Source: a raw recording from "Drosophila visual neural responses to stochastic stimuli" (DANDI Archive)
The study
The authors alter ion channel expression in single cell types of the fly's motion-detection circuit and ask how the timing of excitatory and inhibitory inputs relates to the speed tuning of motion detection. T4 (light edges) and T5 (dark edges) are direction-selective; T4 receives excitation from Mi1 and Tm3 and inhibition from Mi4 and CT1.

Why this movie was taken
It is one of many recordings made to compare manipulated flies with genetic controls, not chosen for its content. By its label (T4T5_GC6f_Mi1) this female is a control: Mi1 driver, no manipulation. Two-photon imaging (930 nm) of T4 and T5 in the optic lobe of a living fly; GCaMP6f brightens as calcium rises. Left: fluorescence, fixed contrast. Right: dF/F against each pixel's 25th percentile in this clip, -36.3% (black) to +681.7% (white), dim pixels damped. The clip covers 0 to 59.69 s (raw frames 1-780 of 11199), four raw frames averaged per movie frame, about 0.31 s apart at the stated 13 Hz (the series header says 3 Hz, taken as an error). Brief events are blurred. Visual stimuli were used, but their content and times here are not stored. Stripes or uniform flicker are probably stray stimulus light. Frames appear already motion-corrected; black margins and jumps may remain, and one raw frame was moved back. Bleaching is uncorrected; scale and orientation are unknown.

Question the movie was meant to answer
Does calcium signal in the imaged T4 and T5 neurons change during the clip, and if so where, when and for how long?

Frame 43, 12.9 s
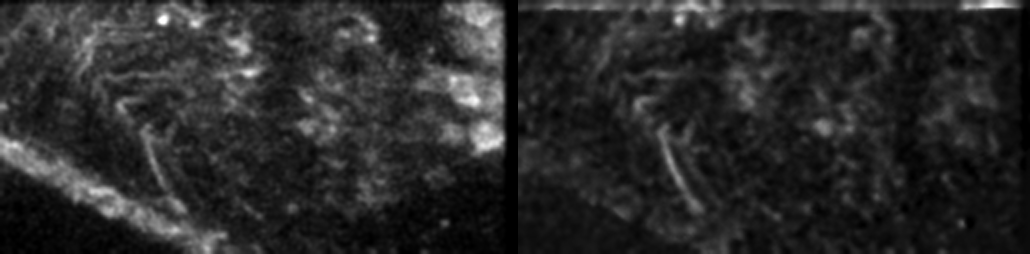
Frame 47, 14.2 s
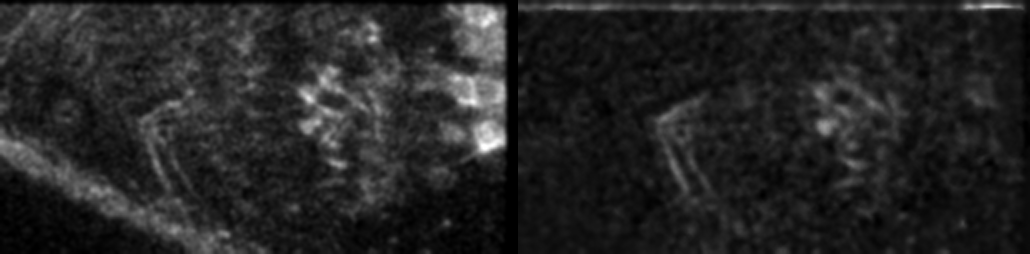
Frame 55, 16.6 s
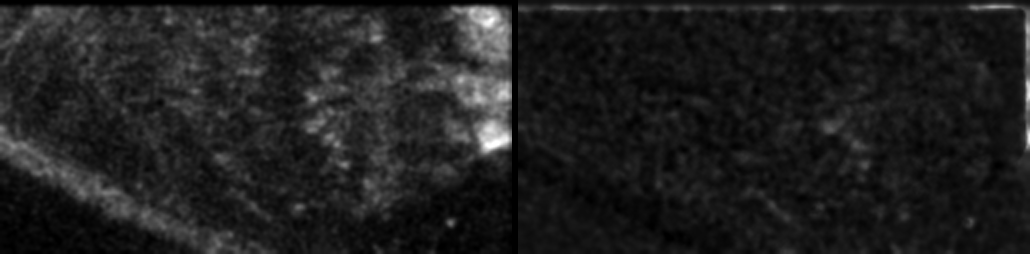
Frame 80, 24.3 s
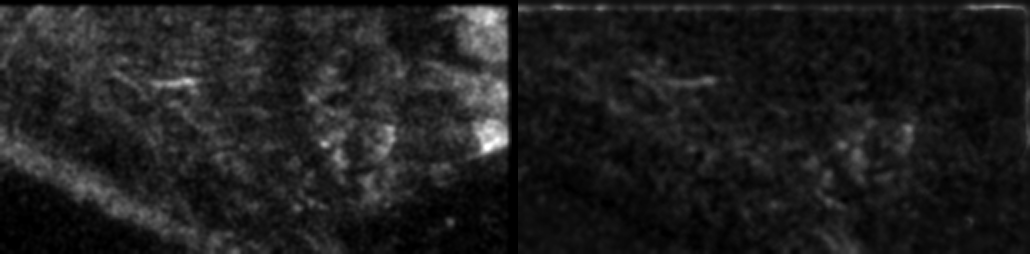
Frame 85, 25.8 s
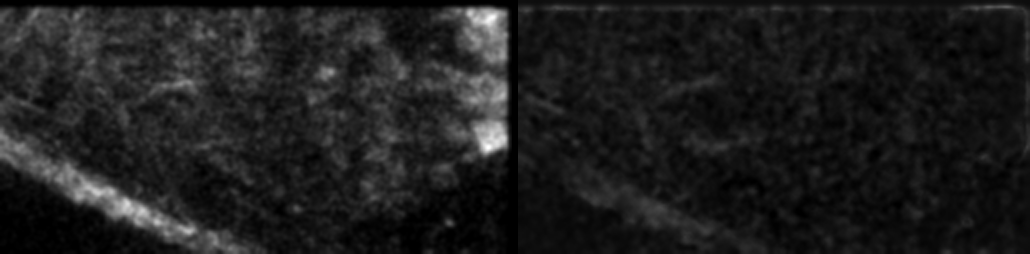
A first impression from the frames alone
The same axon paths appear to light up in sweeps of opposite direction. Seen: the straight axon rising from the sheet and the two intense terminals at the far end appear in nearly the same places at 12.3 to 12.9 s (sweep away from the margin) and 33.8 to 34.2 s (toward it). A different bent axon, with the same bend and arm, appears at 25.5 s (away) and 47.7 s (toward). Established: each T4/T5 subtype prefers one direction, and the axons of all subtypes of one column can run close together. Inference: either neighbouring subtypes of one column are not resolved, or some cells respond in both directions. The pairing also suggests two response types, 12 with 34 s and 24 with 47 s, each using its own path.

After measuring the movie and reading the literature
Two nerve-fibre tracks light in opposite sweeps
In one fly, two thin fibre tracks among its motion-detecting neurons light up at the same place, to within about a pixel, in sweeps that appear to run in opposite directions, most likely because fibres of different cells run too close together to separate, although most other tracks in these sweeps do not match.

Each T4 and T5 neuron prefers one direction and ends in one of four lobula plate layers; T4 answers light edges, T5 dark edges (established). A fibre lit in two opposite sweeps needs explaining. What would settle it, the stimulus log, single-cell labels, repeats and tracing to a layer, is unavailable, so cause is inferred.

The two fibres the reader named do recur. The straight axon lies at x 81.5-82.3 in frames 41-45, 81.9 in frame 112 and 81.0 in frame 113; the bent axon's stem and arm agree within about one to two pixels, against a profile about five pixels wide. Pattern matches for selected frames beat every distant shift (0.46 and 0.61). But this is not general. Of ridge segments, 0 of 11 and 2 of 7 are shared between the 12 s and 34 s sweeps, and 1 of 4 and 0 of 4 between those at 24 s and 47 s. The count is strict, since halves of a single sweep share only 2 of 9 and 4 of 6. Ridge overlap exceeds chance clearly for the first pair only. Terminal matches are not evidence, because quiet frames match as well.

Opposite direction is solid for the first pair in terminal layers. For the second it is weak in this fly: two layers agree, two do not reach significance, and the axon zone has the same sign in both sweeps. Two other flies show opposite sweeps at those times.

Activity near frames 40, 79, 112 and 152 recurs across flies, suggesting two directions times two edge kinds. In this fly and one other the sheet brightens in the first and third sweeps, and in the others only late or not at all; one fly fails for the third sweep and two cannot tell. I infer light edges and T4 for 12 and 34 s, dark edges and T5 for 24 and 47 s. Tracks of the two groups hardly overlap.

For one track serving two directions, I favour blended neighbours. Opposite sweeps fill adjacent layers in four of five other flies; axon pixels are less selective than terminals in three of four flies, one reversing it; and arm and bend of the bent axon change dominance between sweeps. Chiasm anatomy allows close fibres. A single cell answering both ways is not excluded. Optical section thickness, averaging and smoothing could produce the merging.

In other flies the track match is marginal in two of five. The source article could not be opened. Sorting T4/T5 signals by edge and direction is standard. What remains is a modest caution: two axon tracks in one fly, cause undetermined.

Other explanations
(1) The same cell answers both directions (null-direction response): about 20%. For: similar path and bright signal in both, terminals at x 155-172, y 52-72 bright in A and B (1.86, 2.05); lower selectivity in the axon zone. Against: layer separation in 4 of 5 other flies; arm/bend reversal in the bent axon.
(2) For the second pair (C/D), the directions at this fibre are not truly opposite: about 10% overall, higher for that pair alone. For: latency in the axon zone has the same sign in C and D. Against: opposite in other3 and other6 at the same times.
(3) Processing: under 5% for the bright fibres. Registration and shared baseline cannot make specific bright ridges (shifted and quiet controls). However, z projection within the optical section, 4-frame averaging (0.31 s) and 1 px smoothing can merge neighbouring fibres; that is the favoured explanation rather than a separate artefact. The excerpt gives one trial per direction. The 25th-percentile baseline and static structure do inflate terminal correlations.
(4) T4 and T5 fibres overlapping within a pair: under 5%; A/B tracks do not match C/D tracks.

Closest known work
Nearest: PMC13211874 (opened, passages): T4/T5 recordings start with ON and OFF edges in four directions and axon-terminal pixels are sorted by contrast and direction. Same logic as inferred here; different laboratory; terminals, not axon tracks.
PMC8769539 (opened, passages): same cells and indicator sorted by ON/OFF edge and layer; subtypes cover overlapping visual space. No axon tracks.
PMC5582866 (opened, passages): four T4 and four T5 per column, each direction-tuned and ending in one layer.
PMC7069908 (review, opened, passages): adjacent layers represent opposite directions.
PMC6797552 (opened, passages): T4 neurites run in bundles holding several columns, T5 in sheets between lobula and lobula plate; anatomy only, and it does not show that opposite subtypes of one column are nearest neighbours.
PMC5047565 (opened, passages): overlap of terminal regions, diagonal versus cardinal motion.
Left as new: only the sight of two axon tracks reused by apparently opposite sweeps, in one fly.

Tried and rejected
First registration failed on a library argument, replaced in a check. Terminal-zone correlation dropped as evidence (quiet control 0.46). The claim that the same paths light in general was dropped after the ridge count. AB-CD direction-map agreement: 0.98 in other2 (44 pixels), 0.86 other3, 0.79 other6, but 0.13 other4 and -0.08 main, so no layer identity was assigned in main. Row-latency fit failed in other2 (curved layers) and found too few rows for C and D in main. Sheet timing as an ON marker: supported in main and other3, contradicted for B in other4, uninformative in other2 and other6.

